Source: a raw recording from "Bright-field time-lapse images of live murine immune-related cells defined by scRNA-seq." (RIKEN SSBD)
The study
The depositors filmed single live mouse cells without labels, then isolated each with an automated cell picker and profiled it by single-cell RNA sequencing, which gave its type. One set covers three cell lines (T cell, leukemia, hematopoietic progenitor), apparently imaged as a mixture (inferred from the file name); another covers primary blood CD4+ T, CD8+ T and B cells.

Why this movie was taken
It is one of many recordings in a collection pairing live-cell images with sequencing-defined types; it was not chosen for any event and may be uneventful. This cell was assigned to the leukemia line. Greyscale bright field, one focal plane, Nikon Ti2-E inverted microscope, 20x objective; brightness is optical contrast and depends on focus, not a reporter. 30 frames, 1 min apart, 0 to 29 min. Field 32 x 32 µm, enlarged 4x from 100 x 100 px (0.08 µm per pixel as shown), fixed contrast, no frames dropped or averaged. The crop appears re-centred on the cell (inferred), so travel cannot be read. No treatment or control is recorded; medium, temperature and substrate are unknown.

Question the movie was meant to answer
What do the outline, size and internal texture of this cell look like over 29 min, and do they change?

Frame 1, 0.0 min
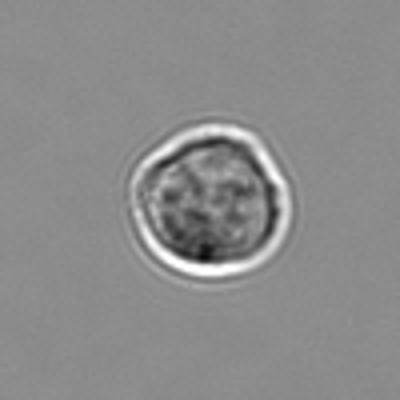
This is a single mouse leukemia cell, a type assigned afterwards by single-cell RNA sequencing rather than by anything visible here. Blood-lineage cells like this generally have a large nucleus in a thin shell of cytoplasm with mitochondria, vesicles and sometimes lipid droplets. Under the membrane, an actin-myosin cortex sets the shape: its tension rounds the cell, and local differences in tension or membrane attachment let it bulge, ruffle or bleb within seconds to minutes. Pumps and channels hold volume steady. With no treatment recorded, the movie probes baseline behaviour: whether shape, size and internal texture hold over 29 min.

The cell now looks intact and only weakly attached, if at all, since it is compact, about 12–13 µm across including its bright refractive edge, with no spread lamella or long protrusion. The cortex is not evenly rounded: one side is smoothly curved, while the opposite side has flatter stretches meeting at blunt shoulders, probably from uneven cortical tension or slow shape change. The mottled interior mixes nuclear and cytoplasmic structure, and no nuclear border can be traced with confidence. A compact dark body lies against the smoothly curved margin, perhaps a granule, droplet or organelle cluster. Nothing shows a cleavage furrow or obvious blebbing, but one frame cannot establish viability or cell-cycle stage.

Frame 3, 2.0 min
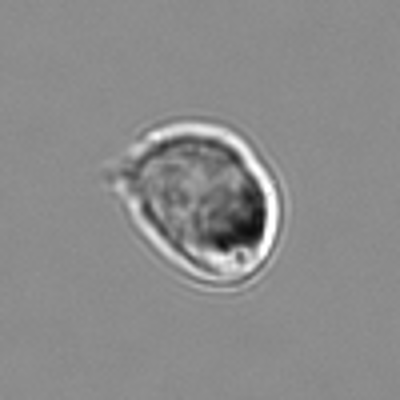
The cell breaks its near-round symmetry within a minute and becomes polarised. By 1 min it is pear-shaped, with a narrow, ruffled tip opposite a broad end. By 2 min it is an oval about 15 µm long including the tip, which now bears a ragged tuft of fine projections. Actin growth at the tip and uneven cortical contraction probably drive this. Although the crop is re-centred, the faint fixed background texture lets travel be read: the cell's centre shifts about 2 µm toward the tip by 1 min, then about 3 µm sideways as the tip moves to another side.

Tip and dark region stay roughly opposite while both swing around the cell by a similar angle. Against the background the dark region moves less than 2 µm while the tip end sweeps several micrometres, so the cell probably pivoted about its dark end, as attachment there would allow; one tip collapsing while another grew could look similar. The moving end is thus the protrusive one, with no net migration yet. Beside the dark region, a pale, smooth lobe holding one small granule has appeared, perhaps a bleb filling with organelle-poor cytoplasm. The dark body I called a granule or droplet has broadened too fast for one fixed particle; it is more likely clustered organelles or a thicker, tilted part of the cell.

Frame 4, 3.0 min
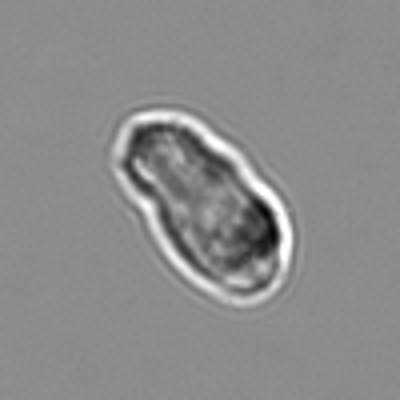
The cell stretches into a blunt-ended, slightly waisted form, about 18 µm long, within a minute. Its flanks narrow as it lengthens, but its outline area still rises by roughly 15%, so it probably flattens as well as redistributing its contents; one focal plane cannot give volume, and swelling need not be invoked. The ragged tuft is gone, and a broad, smooth-edged lobe with mottled contents occupies roughly that end. The tuft probably retracted or merged into this lobe, driven by actin growth, by cortical squeezing, or both. Against the fixed background texture, the lobed end advances about 4 µm while the other end stays within about 1 µm. The lobe is therefore a true protrusion from a stationary body, which supports the tip having been a protrusive front.

Shallow indentations on both flanks suggest a band of stronger cortical tension behind the lobe. Mottled texture continues through this waist, and nothing else indicates division, so a cleavage furrow seems unlikely.

The dark region remains toward the other end, now narrower and hugging one flank. The pale area beside it has shrunk and its granule can no longer be made out; a refilling or retracting bleb would fit, as would tilt or refocusing.

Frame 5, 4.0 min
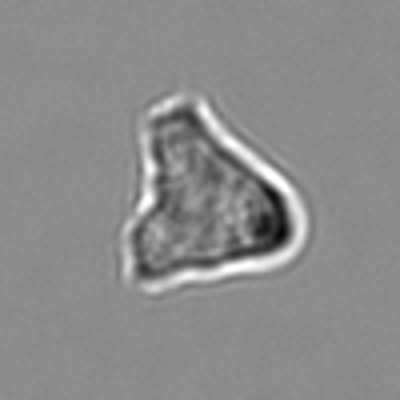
The cell now splits its lobed end into two blunt protrusions, going from a waisted capsule to a three-cornered form within a minute. They sit about 15 µm apart, with a concave edge between them, opposite the single rounded end holding the dark region. Against the fixed background texture, one protrusion stands where the earlier lobe was, while the other is new and reaches about 5 µm beyond the previous outline. In migrating leukocytes, a front can divide into competing actin-driven protrusions while myosin tension keeps the rear rounded [PMC10150694]. That probably fits here, but the dark end has stayed within about 1 µm of its place since 3 min, so the cell is protruding from a held end rather than travelling.

The waist has gone, which further weakens cleavage. Outline area is now about a fifth larger than at 2 min, probably because the cell has spread thinner; swelling cannot be excluded from one plane. The pale area beside the dark region has vanished, as a retracted bleb or a tilt would allow. Within that region, a compact dark body about 1.5–2 µm across now stands apart from the dark margin, perhaps an organelle cluster.

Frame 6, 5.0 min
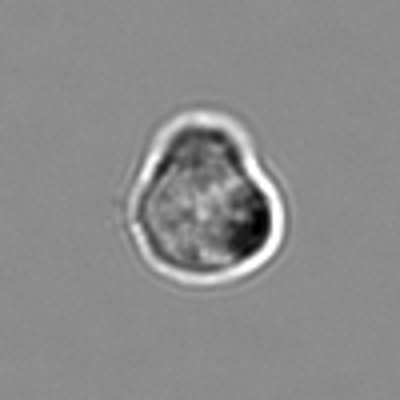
The cell gives up its forked form and contracts within a minute into a compact pear, about 12 by 14 µm, with one broad, smooth lobe. Against the fixed background texture, both protrusions withdraw by about 3–4 µm toward the dark end, which stays near its place, and the cell's centre returns to within 3 µm of its starting point. The excursion therefore brought no lasting advance. The broad lobe may be the upper protrusion, shortened and swept across, or a new bulge. Neutrophils with competing fronts keep one and retract the other [PMC10150694]; here both pull back, so a general contraction with loss of adhesion at the protrusions fits better. A faint irregularity outside one margin could be a remnant of the withdrawn edge.

Outline area falls by about a sixth, as expected if a cell that had spread thin thickens again while rounding; volume loss is not needed. The dark region stays on the same flank, but has broadened and absorbed the separate dark body, consistent with crowded organelles or a thicker, tilted part of the cell. It now lies obliquely to the lobe, no longer clearly opposite, so the front-rear axis I favoured is less secure. Such quick reversal suggests these protrusions are transient.

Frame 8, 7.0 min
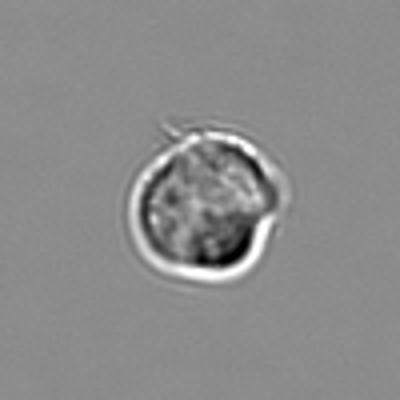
The cell finishes withdrawing its lobe and rounds up, while small bulges come and go around its edge. By 6 min the broad lobe has tapered to a blunt point, and by 7 min the body is nearly round, about 12–13 µm across, probably as cortical tension overcomes protrusion. A hair-like process about 2 µm long now projects near the former tip. It could be a retraction fibre still tethered to the substrate, or a filopodium.

A faint-edged bulge swells from the flank opposite the dark region at 6 min and is gone by 7 min, when another, bounded by a sharp notch, stands beside the dark region. Both could be blebs, where membrane lifts off weakened cortex, or thin actin-driven ruffles. The 5 min irregularity may have been the start of the first bulge rather than a remnant.

The dark region shifts along the margin, so the cell may also be rolling. No stable front is visible, and a one-sided notch does not suggest cleavage.

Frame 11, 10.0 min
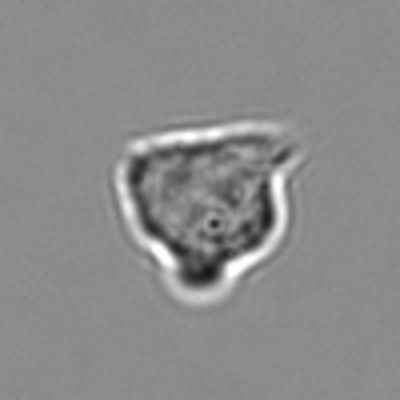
The cell repolarises, gathering its dark region into a knob at one end and broadening at the other. By 8 min it is a teardrop with the dark material at the point and the notched bulge gone. By 9 min a neck sets off a rounded knob about 5 µm across including its edge, and it persists at 10 min while the opposite side flattens into an edge about 13 µm wide. This resembles a uropod, the myosin-rich rear to which organelles such as lysosomes move in motile leukocytes [PMC8184920]. Actin growth probably widens the opposite side, which moves outward by about 2–6 µm between 8 and 10 min. The knob's soft, wide halo suggests it sits out of focus, so tilt or thickness may darken it; a large bleb remains possible.

A short spike on the broad side at 9 min is gone by 10 min, when a thin, cleft projection extends from the other corner, so protrusion sites there still change quickly. The front-rear axis I doubted at 5 and 7 min now looks more plausible. Against the fixed background texture, however, the knob stays within about 1 µm of its place, so it acts as a held end rather than a rear drawn along behind a moving cell. A newly distinct granule could be a vesicle or droplet brought into focus.

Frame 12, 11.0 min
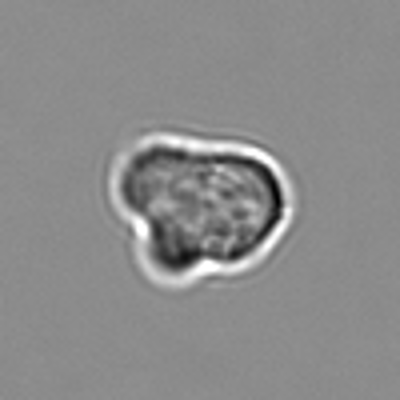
The cell withdraws its broad, flat side and shifts its bulk into one flank, so the simple front-rear layout of 10 min does not hold. Against the fixed background texture, the flat edge recedes by about 3 µm and the cleft projection is gone, but the flank just below that projection moves outward by about 2–3 µm as a smooth arc with a thick dark margin. The cell's centre moves about 3 µm the same way. Cytoplasm was probably squeezed there by contraction elsewhere, since the arc has no ragged, ruffled edge. The blunt lobe at the opposite corner has not pushed out: its outer edge has drawn in by about 2 µm, and it stands out mainly because the notch beside the knob has deepened.

The knob persists for a third frame and keeps its place, but sits on a broader base, with dark material still at its end. Blebs usually regrow a cortex that retracts them, although some migrating cells stabilise theirs [PMC3989058]; at this persistence a uropod-like end or a stable, constricted bulge seems more likely. The flank now expanding lies to one side of it, which weakens the uropod reading.

Sharp indentations flank the knob, probably from local cortical tension; their off-centre position argues against a cleavage furrow. The distinct granule is no longer identifiable, probably because it moved out of focus as the cell reshaped or tilted.

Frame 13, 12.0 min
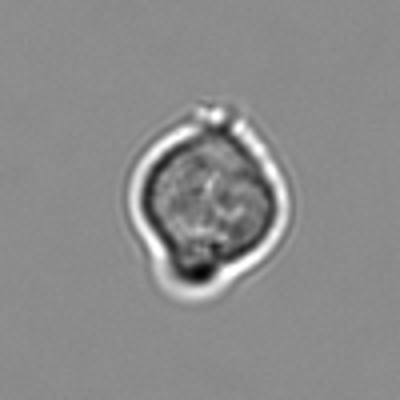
The cell draws back the flank it expanded a minute ago and rounds its main body, while the knob persists and a ragged tuft forms almost opposite it. Against the fixed background texture, that smooth flank recedes by about 2 µm and the side opposite the knob moves out by about 3 µm, carrying the tuft. The blunt lobe is absorbed because its surroundings fill in, its own edge moving by only about 0.5 µm. Cortical tension on one flank probably pushed contents toward the other side; the outline gives no clear sign of volume loss. The tuft, about 2–3 µm wide, breaks the otherwise smooth edge and is probably a small actin-rich ruffle or cluster of filopodia.

The knob, now in its fourth frame, has narrowed and carries a compact dark cap, perhaps crowded organelles or a thick, out-of-focus part. A ragged tip opposite the dark end repeats the 2 min arrangement, so the cell may be returning to one polarity axis. The knob has not shifted measurably while the rest of the cell reshaped, which restores some weight to a stable, held rear but still shows no travel.

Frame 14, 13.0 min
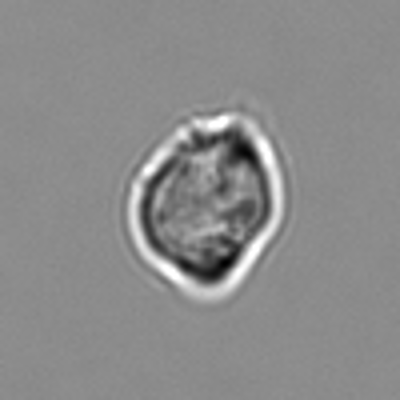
The cell relaxes its knob back into the body and widens the ragged end opposite, keeping the same long axis in a simpler form. The knob's neck has gone, leaving a blunt, tapered end, probably because tension around the neck eased and the knob's contents merged with the main body. Its compact dark cap is now a broad band along that tip, which fits spreading organelles or a change in thickness or tilt better than one solid body.

The tuft has become a flatter, scalloped edge about 4–5 µm wide. Actin-driven ruffling may have spread sideways there, though a tuft folding back into the cortex would look similar. A new dark patch at the adjacent shoulder shows that darkness is not confined to the supposed rear, so my earlier use of it to mark a uropod was too confident. The persistent axis still allows a front-rear reading, but losing the neck makes a stable uropod less likely.

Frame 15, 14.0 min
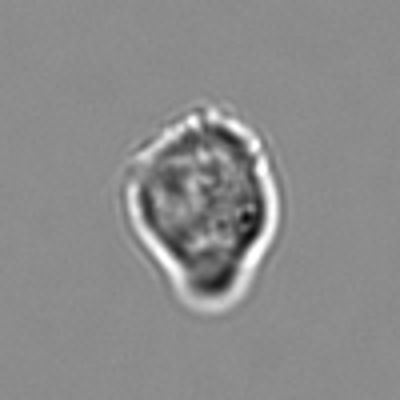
The cell squeezes its tapered end back into a blunt knob while the opposite side becomes a wider, irregular edge, and the whole cell moves about 5.5 µm within the minute, away from the knob. Against the fixed background texture, the irregular edge advances and the knob is drawn along behind it by a similar distance, the first clear travel along this axis. Actin growth at the front with contraction behind would explain it; because the outline changes little, a loosely attached cell slipping passively, or a small stage shift, cannot be excluded. The knob is about 5–6 µm across, with both flanks drawn in above it. Cortical tension there probably pushes cytoplasm into the end, which has a paler band at its base and keeps its dark tip.

The scalloped edge has become an angular front about 10 µm wide, with breaks in its rim at the apex and both shoulders. Thin actin-driven ruffles probably now act at several points along it, but partial detachment or folding could look similar.

Because the knob re-forms at the same end and now trails, I gave its loss at 13 min too much weight: this looks like a recurrent contractile rear. The dark shoulder patch has thinned, and a sharp granule about 1 µm across now shows near one flank, probably a vesicle or droplet coming into focus.

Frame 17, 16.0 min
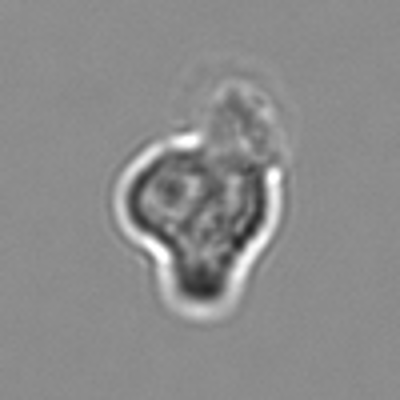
The cell pushes out a thin, sheet-like protrusion opposite its knob, the clearest sign yet of a front-rear axis. At 15 min the broad side is a dome about 13 µm wide whose bright rim fades at both shoulders, with a faint veil outside one. By 16 min a low-contrast, mottled lobe about 6 µm long extends from that side, while the other shoulder has rounded up behind a bright rim, enclosing a rounded, dark-centred feature a few micrometres across, perhaps a vacuole or part of the nucleus. Two thin sites probably competed and one won, with actin growth driving the sheet. Its flatness and granular texture suit a lamella or pseudopod better than a smooth, round bleb. Leakage seems unlikely, since the body keeps its sharp edge and texture.

The knob pinches to a tight neck at 15 min, then broadens at 16 min as dark material still fills it. Against the fixed background texture, the sheet reaches about 5 µm beyond the former edge by 16 min while the knob end is drawn up by about 1.5 µm. Since 14 min, however, the body itself has barely advanced. This supports the contractile-rear reading and weakens the detachment or folding I allowed for the front at 14 min, but the sheet is so far a probe rather than sustained migration.

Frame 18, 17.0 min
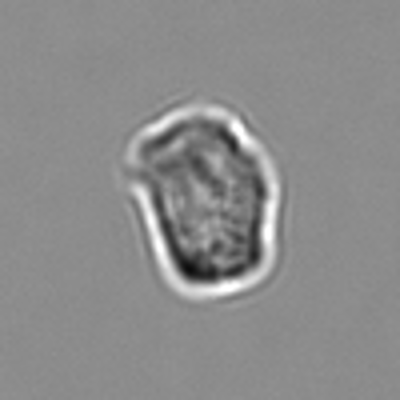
The cell loses its thin sheet within a minute and gathers into a tapered barrel, about 12 by 16 µm, keeping its long axis but merging the knob into the body. A continuous rim now bounds the end where the sheet lay. Against the fixed background texture, that end recedes by about 5 µm while the dark end moves about 1 µm the other way, so the sheet collapsed rather than being filled by an advancing body. Loss of adhesion or actin support under the sheet, with cortical tension drawing it in, would explain this; intact edges and texture again argue against leakage.

The knob's neck has opened into a base about 9 µm wide, probably as tension there eased and its contents mixed forward; dark material still lines that end. At the front, the only clear break in the rim is a gap about 1 µm wide at the shoulder opposite the lost sheet, possibly a new thin ruffle or a small fold. So the axis outlasts individual protrusions, but the sheet I gave much weight at 16 min was not a stable leading edge. The rounded, dark-centred feature in the swollen shoulder is no longer recognisable, perhaps through reshaping or tilt.

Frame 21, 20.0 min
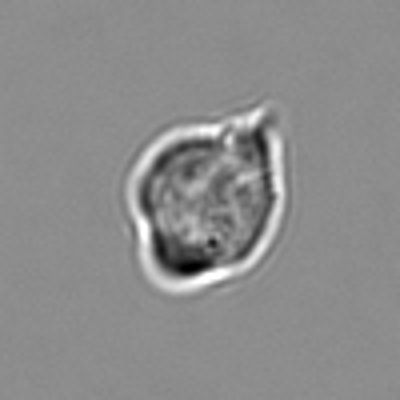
The cell keeps its dark, tapered end while moving its ragged protrusions from one shoulder of the opposite side to the other, and it drifts toward the dark end rather than away from it. At 18 min it is a smooth oval whose rim is broken by a small bright projection and faint wisps; by 19 min that side is broader, with a ragged patch at the same shoulder. By 20 min this shoulder is smooth and a pointed process about 3 µm long rises from the opposite one. Probably one actin-rich ruffle collapsed and another formed, though a fold or a tethered tip could look similar.

Against the fixed background texture, the ruffled side withdraws by about 3 µm between 17 and 19 min while the dark end pushes out by 1–2 µm, and the whole cell slides about 3 µm sideways, toward the new process, by 20 min. A trailing rear should not do this, so the uropod reading weakens: the dark end trailed at 14 min but does not consistently trail. It tapers, then forms a blunt, off-centre bulge with an indentation on one flank, so cortical tension there is probably uneven. A dark granule, probably a vesicle or droplet, stays near the dark end from 18 to 20 min, its changing size and ring fitting altered focus. The dark end therefore keeps its shape better than the ruffled side, without fixing the direction of movement.

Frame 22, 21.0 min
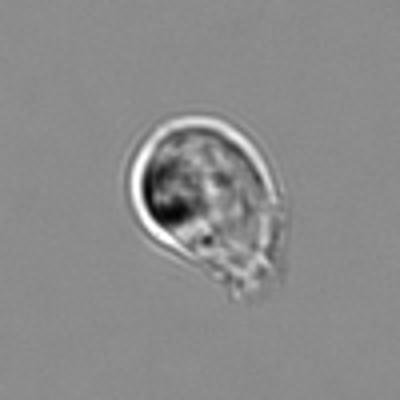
The cell drops its pointed process and rear bulge within a minute and opens a new ragged, thin edge on a different flank, so its polarity axis swings again. The old process site and the bulge are now parts of one smooth, continuous arc, probably because cortical tension rounded them. On the side beyond the granule, the bright rim is lost over about 8 µm, and mottled cytoplasm grades into a fringe of small projections, making the cell about 15 µm long. Against the fixed background texture, the whole cell has also moved about 6 µm away from the old process and toward the side bearing the fringe and the former dark end. Actin-rich ruffles or a thin, folded lamella probably form this edge and may have led that move, although passive slipping of a weakly attached cell, or a stage shift, could look similar. Local membrane rupture seems unlikely, since the body keeps its dark region and texture.

Simple rolling does not explain the change: the fringe lies farther around the cell than the dark region has shifted, and the granule barely moves within the cell. The dark region now sits on a flank, oblique to the fringe, and the cell moved broadly toward where it had been, so it does not mark a fixed rear.

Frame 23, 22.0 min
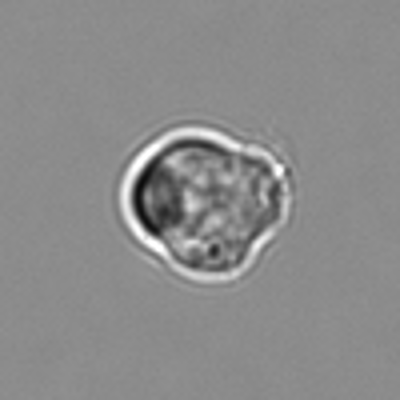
The cell withdraws or refills its ragged edge within a minute and becomes a compact, three-lobed body about 12 by 14 µm, bounded again by a nearly continuous rim. One smooth lobe now holds the granule where part of the fringe lay. Cytoplasm may have flowed into that thin region, or the fringe may have retracted as the cortex bulged nearby. The recovered edge further weakens the rupture I considered at 21 min.

A second lobe, at the far side from the dark margin, has a thinner, uneven rim with a bright point about 1 µm across, perhaps a small actin-rich ruffle or fold. Shallow indentations separate the lobes, probably from uneven cortical tension; their arrangement around several lobes does not suggest one cleavage furrow.

The dense dark patch has faded, leaving a narrow crescent along the margin, as spreading organelles or altered thickness or focus would allow. The granule shifts by only about 1 µm, so large in-plane rolling remains unlikely.

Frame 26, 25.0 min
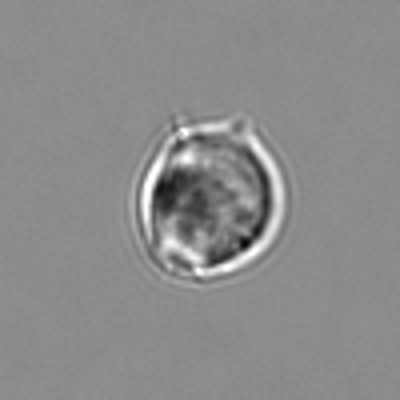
The cell rounds its body and makes only small, thin protrusions, carrying them from one side to another. By 23 min the three lobes have merged and the side opposite the dark margin has become an angular, straight-edged flap with a pointed corner. By 24 min it narrows to a faint tip, and by 25 min a flat edge about 5–6 µm wide, with a tiny projection at each corner, lies roughly a quarter-turn away. Cortical tension probably rounds the body while actin-rich ruffles form and collapse locally; rolling could explain part of the shift.

A pale band about 7–8 µm long crosses the cell at 23–24 min, meeting a bright point at the rim, then disappears. A surface fold or ruffle seen from above fits best. No paired furrow or daughter cells follow, so division is unlikely. At 25 min a bright arc sets off a 3 µm pocket at another margin, perhaps a small bleb lifting off the cortex or a fold.

The granule can no longer be followed with confidence.

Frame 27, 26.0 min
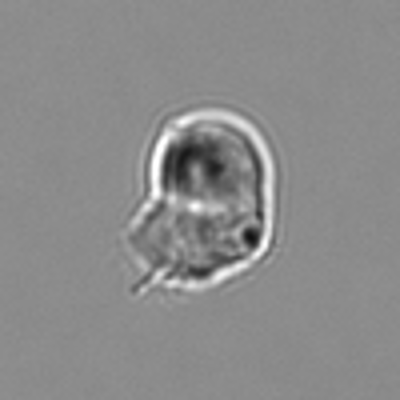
The cell transfers its protrusive activity to the opposite side within a minute. The flat edge and its corner projections have rounded into a smooth dome, probably under cortical tension, while an angular, weak-rimmed lobe now reaches about 2–3 µm beyond the flank near the former pocket. Against the fixed background texture, the lobed side lies about 4–5 µm beyond the 25 min outline, the dome's edge has drawn in by about 2.5 µm, and the cell's centre has moved about 3.5 µm toward the lobe, so the new front is already carrying the body. Its mottled contents and straight edges suit a thin, actin-driven lamella better than a bleb, so the 25 min pocket was more likely the start of this protrusion or a fold than the small bleb I suggested. A straight process about 3 µm long beside it could be a filopodium, a ruffle edge or a tethered retraction fibre.

A pale band separates the dome, which holds the dark region, from the mottled, probably thinner half. It may mark a step in thickness or a surface fold; only one flank is notched, so cleavage remains unlikely. A dark granule about 1.5 µm across sits near where a smaller dark spot lay within the cell at 25 min, probably a vesicle or droplet coming into focus. That near-fixed position within the cell argues against simple in-plane rolling.

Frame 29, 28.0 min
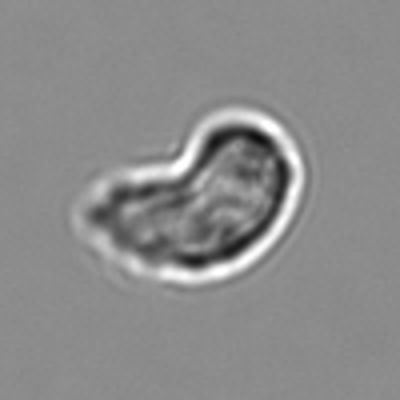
The cell builds its thin lobe into a thick pseudopod, stretches to about 19 µm, slightly longer than at 3 min, and begins to migrate along it. By 27 min the lobe is a blunt, rimmed arm about 5–6 µm wide with a ragged tip, while the dome stays in place. By 28 min the arm is broader, has swung sideways and ends in a soft, irregular tip, bending the whole cell into a bean. Against the fixed background texture, the arm end advances about 7 µm in this last minute, the dome's edge is drawn forward by about 5 µm, and the cell's centre moves about 6 µm. Actin growth probably extends the tip while cytoplasm flows in behind, perhaps helped by contraction of the dome. Protrusion first, body following, is the order expected of amoeboid crawling. Unlike most earlier protrusions, this one filled rather than vanished; its straight side process is gone, absorbed or withdrawn.

The notch between dome and arm persists as the bean's concave side, while the opposite flank's shallow indentation smooths out, which further weakens cleavage. The pale band lasts to 27 min, then disappears, as a thickness step or fold would if filling evened it out.

The dark region gives way to a dark margin around the body, with a broader halo, so changed focus or thickness may hide organelles there. The granule is no longer identifiable.

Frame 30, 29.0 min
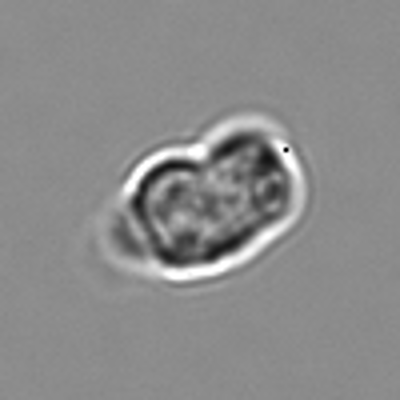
The cell fills its pseudopod and draws in the former dome, moving its bulk toward the arm as the bean straightens into a two-lobed body. Against the fixed background texture, its centre advances another 6–7 µm in this minute: the former dome's edge is pulled forward by about 6–7 µm and the leading side extends by about 5–6 µm. The arm is now a broad, rounded lobe with a strong rim, and the old dome is narrower and blunter. Rear contraction probably drives cytoplasm, perhaps with the nucleus, through the notched region. The notch remains one-sided, so cleavage is still unlikely.

Beyond the arm's new margin lies a pale, smooth flap about 3 µm deep, set off by a dark line. It lies on ground the 28 min tip had not reached, so it is a new extension rather than a remnant left in place: a bleb lifting off the old cortex, or a new thin lamella. In the opposite lobe, a dark patch and a ringed granule reappear, probably through refocusing.

The outline no longer overlaps the cell's 25 min position at all, about 16 µm away, so the cell does migrate here. Over 29 min, outline and texture change almost every minute without division. An active, intact cortex with shifting polarity mostly produced local excursions, and sustained travel came only when one protrusion filled.

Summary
The cell behaves as an active cortex around fairly constant contents. Actin growth probably pushes out thin edges, and actin-myosin tension rounds or squeezes the body; neither was labelled. Starting nearly round, 12–13 µm across (0 min), the cell formed a ragged tip (1–2 min), stretched to about 18 µm (3 min), forked (4 min) and rounded up again by 7 min. Although the crop is re-centred, the faint fixed background texture lets travel be read, and until 13 min there was little: the dark end stayed within a few micrometres while protrusions came and went. From 8 to 20 min it mostly kept one long axis, with a tapered or knobbed dark end roughly opposite changing ruffles. It moved about 5.5 µm away from the knob at 13–14 min, put out a thin sheet at 16 min that collapsed by 17, then drifted back toward the dark end. At 21 min a ragged fringe opened on another flank after a further shift of about 6 µm. The cell stayed compact and nearly in place (22–25 min), then a thin lobe (26 min) filled into a pseudopod and the body followed, migrating about 16 µm in four minutes (25–29 min). Protrusion and contraction probably compete, so that polarity forms, lapses and re-forms. The two single-minute shifts at 14 and 21 min, when the whole cell moved at once, could be passive slipping or a stage shift; the final migration, led by a visible pseudopod, is much harder to explain that way.

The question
For outline, the movie answers clearly: it changes almost every minute, from near-round (0, 7 min) to knobbed (14 min), fringed (21 min) and two-lobed (29 min). For size, it answers partly: length varies from about 13 to 19 µm, or 20 µm with the sheet at 16 min. Outline area varies from roughly 115 to 175 µm², rising when the cell elongates or spreads and falling when it rounds, so flattening probably explains most of it; focus adds some error. The cell ends in an extended phase, so a steady enlargement is not shown, and one focal plane cannot give volume. For texture, it also answers partly: the interior stays mottled while dark regions and granules shift, appear and vanish (0, 14, 21, 29 min), but focus, thickness and rolling could cause much of this. No division or clear rupture is seen. One cell cannot show what is typical of this line, but three other cells assigned to it in this collection also remodel their edges over a minute or two.

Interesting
1. A knob re-forms at the same dark end (9–16 min, relaxing at 13). It holds its place to 13 min and trails at 14 min, but the cell later moves toward it (16–21 min). It could be a uropod-like contractile end or an adhesion that anchors the cell, rather than a fixed rear. Two other leukemia-line cells keep a similar round knob for most of their recordings, though an attached small body could look alike. Confidence is moderate for recurrence, low for identity. Label myosin II, ezrin and adhesion sites, and inhibit ROCK or myosin.

2. Most protrusions collapse within a minute or two, but the last one fills (26–29 min), and only then does the cell leave its place. Cytoplasm, perhaps with the nucleus, may need to enter a protrusion before it lasts and carries the body. Confidence is high for the contrast in this cell, low for the cause. Use faster three-dimensional imaging with actin and nuclear labels, and compare protrusion lifetimes with adhesion and filling across many cells.

3. Ragged, thin edges (21 min) and a smooth, pale flap behind a dark line (29 min) suggest that the cell may mix actin-driven ruffles with blebs. Confidence is low, since the flap could be a lamella. Image membrane and actin together: a new bleb should initially lack cortical actin [PMC3989058]. Then compare Arp2/3 with myosin inhibition.

